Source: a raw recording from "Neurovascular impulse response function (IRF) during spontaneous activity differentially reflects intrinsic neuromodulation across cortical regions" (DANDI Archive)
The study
The authors use widefield imaging of the dorsal cortex of awake, head-fixed mice to relate spontaneous neuronal calcium, release of norepinephrine or acetylcholine, and haemoglobin changes, while pupil, whisking and body movement track arousal.

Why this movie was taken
It is one of many resting-state recordings, with no stimulus, and was not chosen for what it shows. Female Thy1-jRGECO1a mouse with GRAB-NE sensor and EEG electrodes; cranial windows over both hemispheres, anterior up (the picture may be rotated or mirrored). Three panels show the same field: left, neuronal calcium (jRGECO1a); middle, norepinephrine (GRAB-NE); right, total haemoglobin (blood volume). Brightness is change from each pixel's clip median; black is outside the exposed cortex. Single cells are not resolved. Excerpt of 54 s, 181 frames, 0.3 s apart; middle and right panels have every second frame interpolated. Fluorescence was corrected for haemoglobin absorption, but vessel artefacts can remain; motion and bleaching were not corrected. Mean pupil diameter (recording median 40% of eye diameter) was 51-54% at 0-6 s, 39-48% at 6-36 s, 50-55% at 36-50 s, then 44%. Spatial scale not recorded.

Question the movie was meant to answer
How do spontaneous calcium, norepinephrine and blood volume vary over the cortex and in time, and does the coupling between neuronal activity and haemodynamics depend on neuromodulation?

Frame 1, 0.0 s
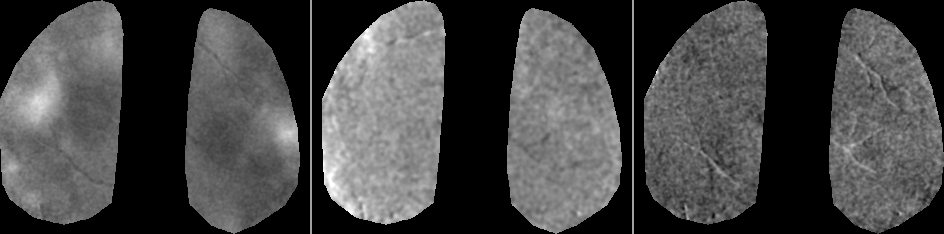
The exposed dorsal cortex combines three linked systems. Thy1-expressing excitatory neurons report population activity through jRGECO1a, summed over many cell bodies and processes. Locus coeruleus axons spread through the cortex and release norepinephrine, which GRAB-NE reports from outside the cell. Pial and penetrating vessels carry the haemoglobin. From other work, active neurons and astrocytes dilate nearby arterioles within about a second or two, while norepinephrine can both raise neuronal excitability and constrict vessels. The recording asks how these influences combine as arousal drifts without a stimulus.

The pupil is wide compared with the recording median and body movement over these first two seconds averages 2.8 mV against a median of 1.1, so the mouse is probably aroused and stirring. Neuronal activity is local: a strong calcium patch occupies lateral cortex in one hemisphere, with a smaller one at the lateral margin of the other, while medial territory is quieter. These patches probably lie in somatosensory cortex. Norepinephrine is far more even, somewhat above its median in the hemisphere with the stronger patch; the brighter lateral rim there may be an edge or motion artefact. Blood volume is low, about 0.5 µM below its median, with no clear rise matching the patches. The sharp vessel lines could reflect calibre change or slight brain movement.

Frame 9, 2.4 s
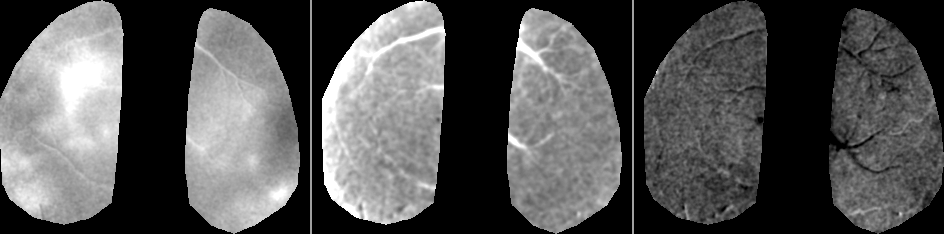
Excitatory activity moves between cortical areas over fractions of a second, then builds into a strong, lopsided burst. The lateral patches seen at the start fade within 0.3 s, and the lateral margin of the opposite hemisphere fires again at 0.9 s with an anterior patch. By 1.5 s, posterior-medial areas of both hemispheres are active. Calcium then rises broadly, and by 2.4 s central-medial cortex fires on both sides, near 7% in one hemisphere and 4% in the other. Body movement is at its highest in the clip around this time, so this may be limb sensorimotor cortex.

Blood volume rises across both hemispheres at 1.8 s, with an extra 0.4 µM at the lateral margin that fired at 0.9 s, as expected if its arterioles dilate within a second. By 2.4 s the whole cortex has lost about 1 µM, which is too uniform and quick to be local relaxation alone; pressure, breathing or brain movement may contribute.

The norepinephrine signal brightens by more than 1% across tissue at 0.6 s and is mostly gone by 1.2 s. At 2.4 s it brightens again, mainly along large vessels losing haemoglobin. In CA1 neurons GRAB-NE responses took many seconds to halve (PMC10272411), so these brief swings are probably largely absorption or movement.

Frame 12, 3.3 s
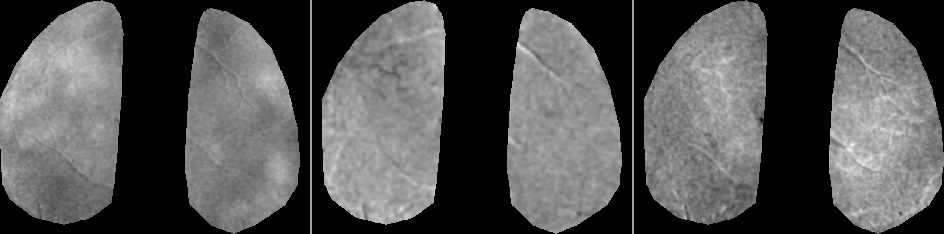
The excitatory burst peaks on the second side, then decays at different rates in the two hemispheres, and blood volume rises as it fades. At 2.7 s the first central-medial territory is still near its maximum, while the mirror-image area across the midline reaches about 6%. The weaker side is down to 4% by 3.0 s; the stronger side stays above 6% until then and is still near 3% at 3.3 s. The pairing may come through callosal connections or a shared drive, with local circuits setting how long each side lasts.

Haemoglobin is already rising over central cortex of both hemispheres by 3.0 s, with fine branching vessels brightening around the burst sites by 3.3 s. This fits arteriolar dilation within about a second, although interpolation blurs the exact course. The rise is at least as strong on the weaker-calcium side, so local firing alone may not set its size; recovery from the preceding low blood volume may contribute.

Norepinephrine shows no tissue-wide surge. Its vessel brightening fades as haemoglobin recovers, and dark branches appear near the newly filled vessels, favouring residual absorption over release.

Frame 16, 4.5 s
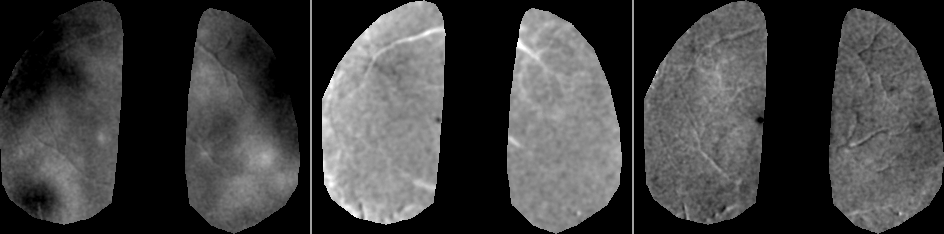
Excitatory activity now falls sharply in anterolateral cortex of both hemispheres. A lateral patch, perhaps somatosensory, flares at 3.9 s and dissipates, while calcium ahead of it drops in one hemisphere. By 4.5 s the drop has deepened and appears in the opposite anterolateral cortex too. Posterior-lateral cortex opposite the flare stays active, so this is a regional redistribution. The rough symmetry suggests a shared withdrawal of drive or local inhibition. Extra blood absorption is an unlikely cause, because haemoglobin is falling.

Blood volume peaks near 3.6 s, about a second after the earlier burst's calcium peak, then declines by 4.5 s, as expected if dilated arterioles are relaxing. The 3.9 s flare has evoked no clear local rise yet.

The norepinephrine signal stays dark along the blood-filled branches until about 4.2 s, then brightens across tissue and most strongly along large vessels. Release may contribute, but falling absorption or motion could too, and interpolation blurs the onset.

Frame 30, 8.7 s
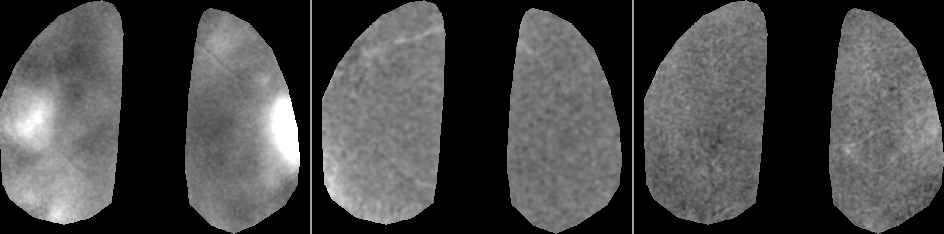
Excitatory drive returns to the anterolateral cortex that fell silent, then settles into paired lateral bursts. The drop lifts by 5.1 s, so it was a brief withdrawal of firing, and a posterior-lateral burst follows in one hemisphere at 5.4 s. Activity then jumps between sites: two patches light up in one hemisphere at 6.6 s while the opposite anterolateral cortex is low. At 8.4 s the lateral margin of one hemisphere bursts, and by 8.7 s a matching lateral site fires opposite, probably somatosensory cortex, recruited through callosal links or a shared thalamic drive. Average whisking and body movement at 8-10 s are at their recording medians, so no strong movement accompanies this burst.

The norepinephrine signal peaks near 4.8 s, 1-2% above its median, and is back near the median by 6.0 s, with a rebound at 6.6 s. The pupil narrows only after about 6 s. Because the fall is this quick and starts as haemoglobin recovers from its 4.8 s dip and the vessel brightening fades, residual absorption probably explains much of it, though lower locus coeruleus output could add to it.

Blood volume dips again near 7.2 s, then becomes more even. The bursts are too recent at 8.7 s to judge their whole vascular response.

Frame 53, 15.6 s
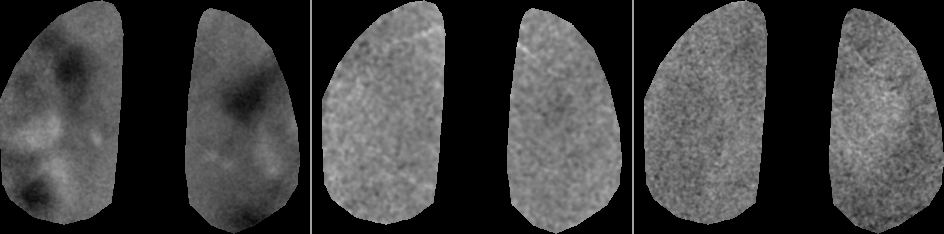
Local firing now shows a clear vascular response. The lateral margin that burst at 8.4-9.0 s is already holding more blood by 9.0 s, and by 9.6 s exceeds the rest of the cortex by 1.2 µM, as expected if its arterioles dilate about a second after firing starts. Its partner in the other hemisphere gains only 0.1-0.2 µM after a burst of similar height, so the response is not set by peak firing alone. A second paired lateral burst at 10.5 s brings smaller local rises.

By 12.0 s blood volume is higher across much of one hemisphere, although its lateral neurons are quiet, so a broader vascular influence probably adds to local coupling. Central-medial neurons of both hemispheres then fire together at 12.6-13.2 s, while body movement is raised. Central blood volume peaks at 13.8 s on both sides, more on the side with somewhat weaker calcium, and outlasts the burst before calcium falls in anterolateral and posterior patches by 15.6 s.

During the burst, large vessels near the midline darken in haemoglobin and brighten in GRAB-NE, and one brightens in calcium too, favouring absorption or motion over release. Norepinephrine between vessels dips near 10.8 s and is close to its median at 15.6 s.

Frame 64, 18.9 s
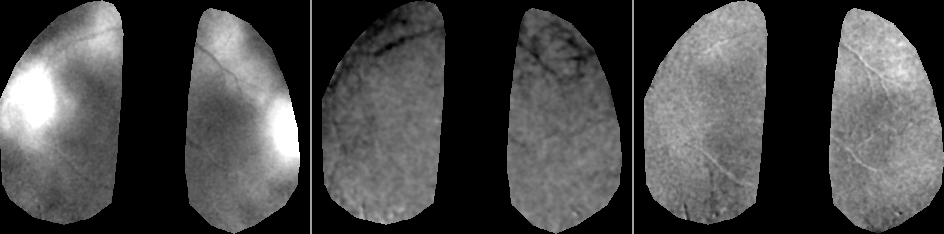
Excitatory cortex passes from a deep, widespread lull into a strong bilateral burst. The withdrawal seen at 15.6 s was still deepening: by 16.2 s calcium is low over both hemispheres, most of all anterolaterally. Firing returns in shifting patches from 16.8 s, spreads through anterior cortex, and culminates at 18.9 s in intense, roughly matching lateral bursts. Shared thalamic drive or callosal recruitment could produce that symmetry, perhaps with rebound from the lull.

Blood volume falls to a low at 16.2-16.8 s, then climbs from about 17.4 s. This rise starts before the strongest firing, so the 18.9 s bursts cannot have caused it; the earlier patches or a broader vascular influence probably did.

Norepinephrine peaks across tissue near 16.2 s and is clearly lower by 18.9 s, opposite to both calcium and blood volume. Waning release could relieve vasoconstriction, but GRAB-NE darkens most along filling anterior vessels, so absorption probably exaggerates the fall.

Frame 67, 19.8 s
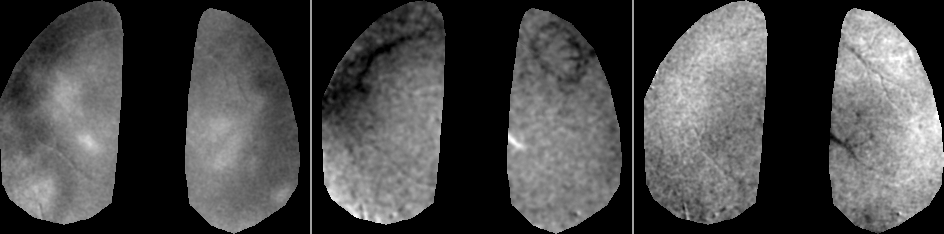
The paired lateral burst gives way to activity across both hemispheres before firing falls. By 19.2 s the stronger side has recruited neighbouring cortex anteromedially, while its partner is shrinking in area, so the two hemispheres share the burst without following identical courses. At 19.5 s the lateral sites have dropped to about 3%, yet average calcium over each hemisphere is at its highest for this episode because central and medial cortex has joined in, so excitation has spread as well as waned. By 19.8 s the lateral sites are below their usual level and small patches persist posteriorly and centrally. Local inhibition or adaptation could end firing this fast, though extra blood absorption may deepen the lateral low.

Blood volume rises through lateral and anterior cortex by 19.8 s, about a second after the burst. The smaller burst's margin gains about 1.4 µM and the larger burst's site 0.8 µM, consistent with dilation whose size depends on local vessels as well as firing.

GRAB-NE darkens anterolaterally where blood increases, but is brighter posteriorly and medially. This split argues against uniform norepinephrine withdrawal and favours residual absorption anterolaterally. A midline vessel reverses contrast oppositely in GRAB-NE and haemoglobin, suggesting movement or a calibre change rather than release.

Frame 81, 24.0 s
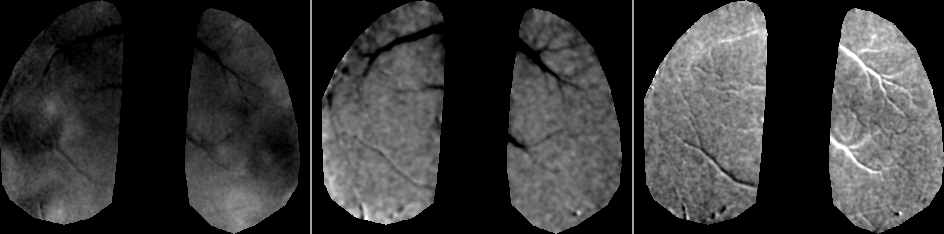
Excitatory cortex runs through another burst and withdrawal, this time with no clear local vascular response. Lateral firing drops further in one hemisphere by 20.4 s. At 21.9 s posterior-lateral and central neurons of both hemispheres fire together, most intensely at one lateral margin. By 22.5 s only scattered patches remain, and calcium then sinks to a broad low by 24.0 s, deepest laterally. Tissue blood volume is not high then, so withdrawn drive or inhibition is likelier than absorption.

Blood volume peaks broadly near 20.4 s, after the 18.9 s burst, and is mid-range by 21.3 s. It rises again at 22.2 s, by about half as much, but this comes only 0.3 s after the firing peak and is weaker than average at the strongest burst site, so local dilation is a poor explanation. By 22.8 s it is back to mid-range. Firing strength alone therefore does not set the response.

The anterolateral GRAB-NE darkening lifts as blood volume falls, strengthening the absorption reading. Tissue norepinephrine is slightly higher at 23.4 s and lower again by 24.0 s, too brief and small a change to show restrained dilation. At 24.0 s, large vessels darken in both fluorescence signals but change haemoglobin in opposite directions, suggesting movement as well as filling.

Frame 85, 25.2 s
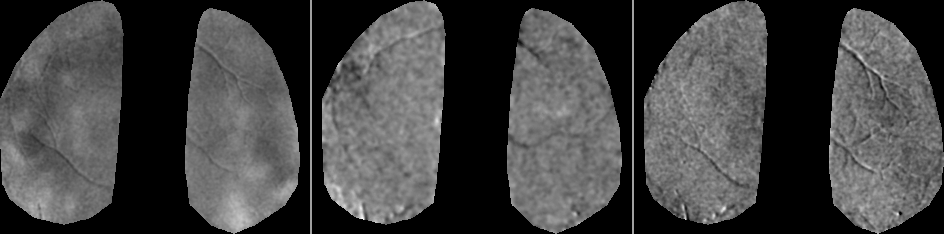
Excitatory cortex climbs out of its lull through brief, shifting local activity rather than another synchronous burst. At 24.3 s a lateral patch fires in one hemisphere and weaker lateral activity appears in the other, while the posterior cortex active at 24.0 s there abruptly falls silent. Lateral sites are low again by 24.6 s, then calcium rises across both hemispheres to near mid-range by 25.2 s, with posterior activity back. Drive is probably returning area by area. Tissue blood volume falls little, so reduced absorption is unlikely to explain the whole recovery.

No clear blood-volume rise follows by 25.2 s. Haemoglobin in the large vessels of one hemisphere fades by 24.6 s, and tissue drifts slightly lower, perhaps because this activity is weak and brief.

Tissue norepinephrine goes from below its median at 24.0 s to slightly above at 24.6 s and back by 25.2 s. Steps of under 1% in 0.6 s also occur with a sensor that cannot respond to norepinephrine, so this says little about release. Paired light-dark vessel edges at 25.2 s suggest some movement.

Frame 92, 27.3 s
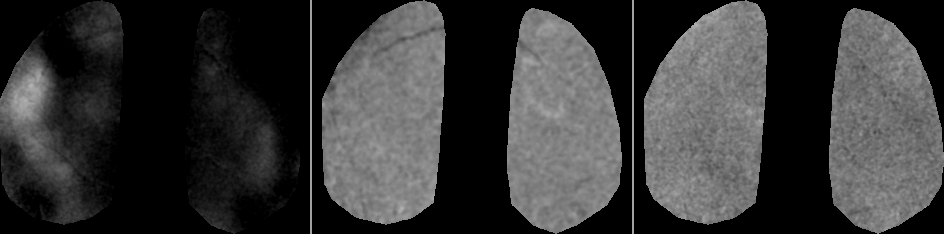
Excitatory cortex passes from small shifting patches into a lopsided lateral burst, surrounded by the deepest fall in firing so far. Central neurons of both hemispheres flare briefly at 25.5 s, and patches appear in posterior-lateral and lateral cortex at 26.1 s. Both lateral margins then fire at 27.0 s while neighbouring anterolateral and posterior areas drop. By 27.3 s one side's activity occupies a posterior-lateral band, but its partner has collapsed and calcium averages 3.6% below its median across that hemisphere. Feedforward inhibition or withdrawn thalamocortical drive, perhaps in a low-arousal state, could do this. Blood volume is not high, so absorption cannot explain the drop.

Blood volume rises by about 0.7 µM over both hemispheres between 25.2 and 25.8 s and has reversed by 26.4 s. No strong, widespread firing precedes it, and it is nearly uniform, so a systemic or mechanical influence, such as pressure, breathing or brain movement, is likelier than local dilation. The 27.0 s burst is too recent for a response.

Tissue norepinephrine stays close to its median through 27.3 s.

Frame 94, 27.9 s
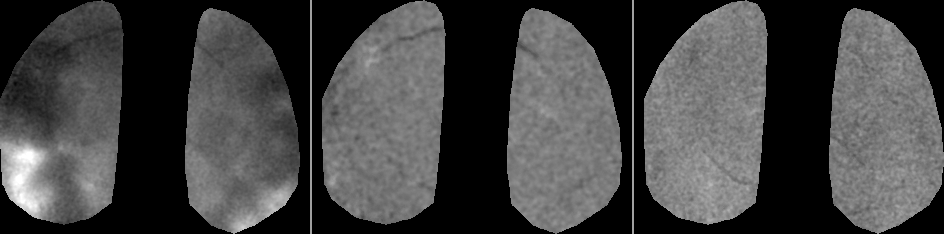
Excitatory firing leaves the lateral cortex and re-emerges in posterior-lateral cortex. By 27.6 s the one-sided lateral burst has collapsed below its usual level, its counterpart territory is low too, and medial cortex of both hemispheres has climbed back from the deep fall. Posterior-lateral neurons that were nearly silent at 27.3 s begin firing, and by 27.9 s they burst intensely in the same hemisphere, with a smaller burst at the opposite posterior-lateral margin. These may be auditory or lateral visual areas. Rebound from the lull, or a shared thalamic or callosal drive, could explain the switch. A strip medial to the stronger burst stays less active, so recruitment is selective.

Blood volume dips slightly at 27.6 s, and interpolation leaves any upturn at 27.9 s uncertain. It is too early for a response to the new burst.

Tissue norepinephrine changes by only 0.1-0.2%, so no release or withdrawal can be read here.

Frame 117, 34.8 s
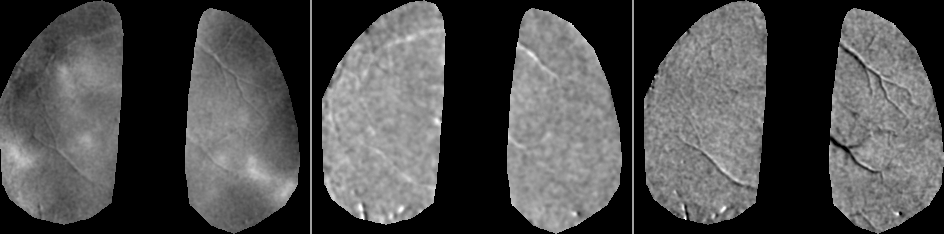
The posterior-lateral burst ends in local silence, and excitatory activity then alternates between shared medial activation and withdrawal. By 29.1 s the bursting areas of both hemispheres are below their usual level, perhaps through inhibition or adaptation. Central-medial cortex of both hemispheres fires at 30.0-30.3 s, falls low with the rest by 31.8-32.4 s, and fires again at 33.0-33.3 s, this time while body movement is raised. Paired posterior-lateral patches appear at 34.8 s.

Blood volume follows each episode. It is 0.3 µM above the field mean at both posterior-lateral sites by 28.8 s, central cortex fills at 31.2 s, about a second after the first medial activation, and fills again at 33.6 s, after the second. The last rise has begun by 33.0 s on one side, so a broader vascular rhythm may add to it.

The norepinephrine signal flashes 1.5% above its median over the whole cortex at 30.0 s and is about 1% below it at 30.6 s, although blood volume changes little; another low comes at 33.0 s. Neither release nor sensor unbinding should reverse so fast, so an optical or mechanical cause is likelier. At 34.8 s, sharp vessel edges change inconsistently between signals, suggesting brain movement.

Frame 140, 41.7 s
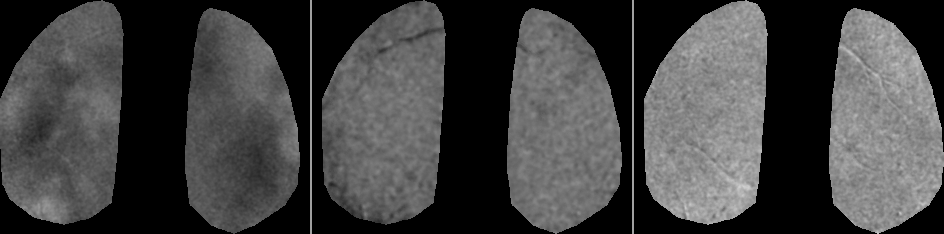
Excitatory cortex now activates in brief bilateral episodes broken by sharp withdrawals. Small patches dominate at 35.4-37.2 s. By 38.4 s, anterior and lateral neurons fire strongly in one hemisphere, with weaker partners opposite, suggesting shared but unequal drive; the burst has collapsed by 39.0 s. At 40.2 s anterolateral cortex of both hemispheres falls about 3% below its median, and 0.3 s later the same territory is the most active, as if drive were withdrawn and then restored. Lateral lows return by 41.7 s. Blood volume is then evenly high, so absorption alone cannot explain such local lows.

Blood volume is near its median at 38.4 s and modestly higher by 39.6 s, then drops until 40.8 s and rises by almost 1 µM at 41.4 s, a second after the 40.5 s activation. This last rise is nearly uniform, so a broader vascular influence probably adds to any local dilation.

Although the pupil is wider after 36 s, tissue norepinephrine shows no sustained rise. Its signal jumps about 2% between 40.2 and 40.8 s and loses more than that by 41.4 s, mirroring blood volume. Such a quick reversal is hard to reconcile with release and clearance, and dark vessels in the low phases keep residual absorption plausible.

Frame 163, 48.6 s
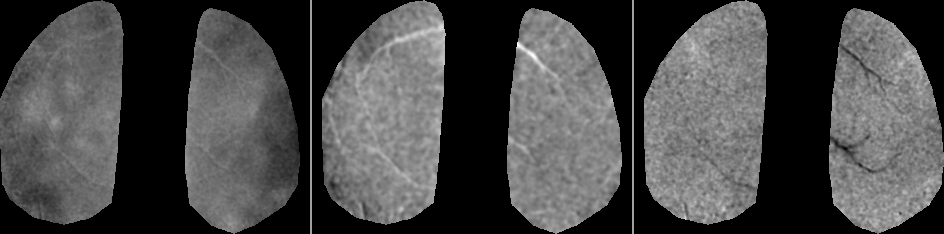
Excitatory cortex builds an intense lateral burst, and this time blood volume answers locally on one side. Anterolateral patches at 42.9 s give way to paired lateral firing at 44.1-44.4 s. By 45.0 s posterior-lateral neurons of one hemisphere fire strongly while anterior and lateral areas opposite fall deeply, perhaps through withdrawn drive or inhibition; 0.3 s later that silent lateral cortex bursts in its turn. By 45.6 s the first burst's site holds 0.7 µM more blood than the cortex as a whole, and at 46.2 s it is 1.3 µM above its median, with fine vessels filled and calcium low, as expected if its arterioles dilated. The opposite site, which fired briefly at 45.3 s, shows no such local filling, so dilation may need longer firing or depend on the vessels supplying it. The calcium low persists at 48.6 s after blood recedes, so absorption cannot be its whole cause.

The norepinephrine signal falls to about 0.9% below its median at 45.0 s, recovers at 45.6 s, and falls further at 46.8 s after blood volume peaks. The first fall is not explained by blood volume, but steps of this size and speed need not be release. Large vessels have lost haemoglobin and brightened in GRAB-NE by 48.6 s, suggesting emptying or movement.

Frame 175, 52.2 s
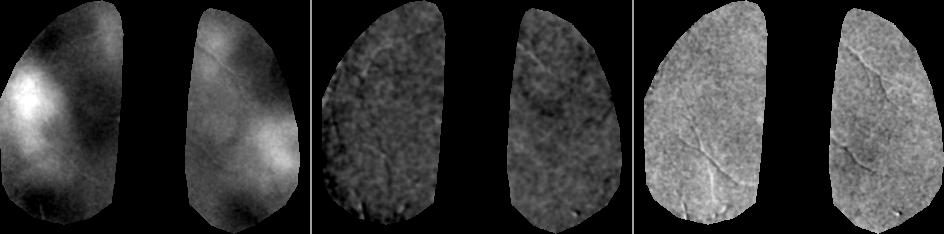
Excitatory cortex fires paired lateral bursts twice, the second set within deep surrounding withdrawal. An anterolateral burst in one hemisphere at 49.5 s is followed by posterior and lateral activity in both at 49.8 s. Lateral bursts build from 50.7 to 51.0 s, collapse by 51.6 s, then return at 52.2 s, larger in one hemisphere, while anterolateral, posterior and some medial cortex falls very low. Blood volume is fairly even, so inhibition or withdrawn drive explains these lows better than absorption. Whisking and body movement at 50-52 s are only slightly above their medians, so no large movement accompanies the first pair.

Blood volume barely changes at 49.2 s, dips at 50.4 s, and is 0.3-0.4 µM above its median at 51.6 s. The last rise could include a response to the 51.0 s bursts, but it is no greater at their sites than elsewhere, implying a wider vascular influence.

The norepinephrine signal drops about 1% at 49.2 s, recovers by 50.4 s, and reaches its clip minimum at 52.2 s, about 1.5% below the median. Blood volume changes little at either low, so absorption is not a full explanation, but falls this quick are not good evidence for reduced release either. The large vessels regain haemoglobin by 49.2 s, so transient filling or movement probably explains their earlier emptying.

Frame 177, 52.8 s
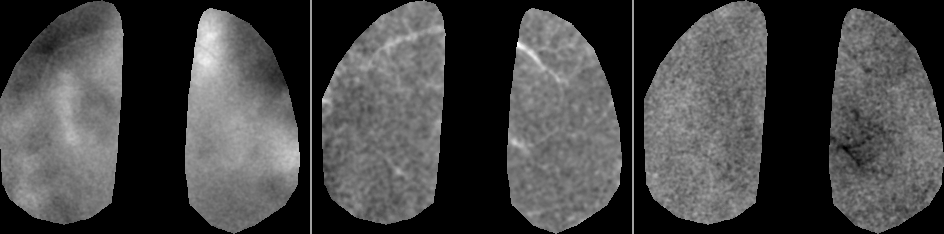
Excitatory cortex ends its lopsided lateral burst and recovers from the surrounding withdrawal within about half a second. By 52.5 s the stronger burst has spread posteromedially to a small, intense focus while its partner fades, so the two sides again share timing but not course. By 52.8 s the burst has collapsed to a weak central strip, posterior and medial firing is back near mid-range, and anterior-medial and lateral neurons of the opposite hemisphere are active. Anterolateral cortex stays low on both sides, so drive or release from inhibition probably returns area by area.

Blood volume falls broadly, most in central-medial cortex opposite the stronger burst, while the stronger burst's own lateral site stays about 0.4 µM above the field. That local excess may be an early dilation response set within the wider vascular swing.

GRAB-NE recovers by more than 1% across tissue in 0.6 s and is brightest along large vessels. Reduced absorption fits better than rapid release, and so quick a rebound makes it unlikely that the preceding low was a true withdrawal of norepinephrine. The paired vessel edges fade from haemoglobin, suggesting that brief brain movement contributed then.

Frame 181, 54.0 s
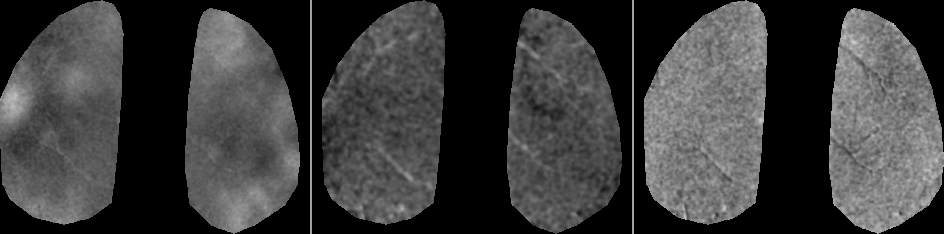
Excitatory cortex falls into another brief withdrawal, then restarts through separate local bursts. By 53.1 s calcium has dropped in both hemispheres, deepest posteriorly and laterally on the side of the last burst. Opposite posterior neurons restart first, at 53.4 s; by 53.7 s a strong lateral burst, perhaps somatosensory, joins them from the silent territory, suggesting rebound or returning thalamic drive. Both are waning at 54.0 s. Blood volume is near its median at 53.1 s, when the withdrawal is already deep, so absorption cannot explain the whole of it.

Blood volume rises to about 0.3 µM above its median at 53.4 s, roughly a second after the 52.2-52.5 s burst, and is back at the median by 54.0 s. The rise is somewhat larger at the burst sites, so local dilation may add to a shared swing. Paired vessel edges at 53.4 s suggest movement.

GRAB-NE falls to about 1.1% below its median across the tissue by 54.0 s, close to its lowest level in the clip. Blood volume is falling at the same time, so absorption predicts the opposite; waning norepinephrine with the narrower pupil is possible, but similar swings reversed within a second earlier, and bleaching was not corrected.

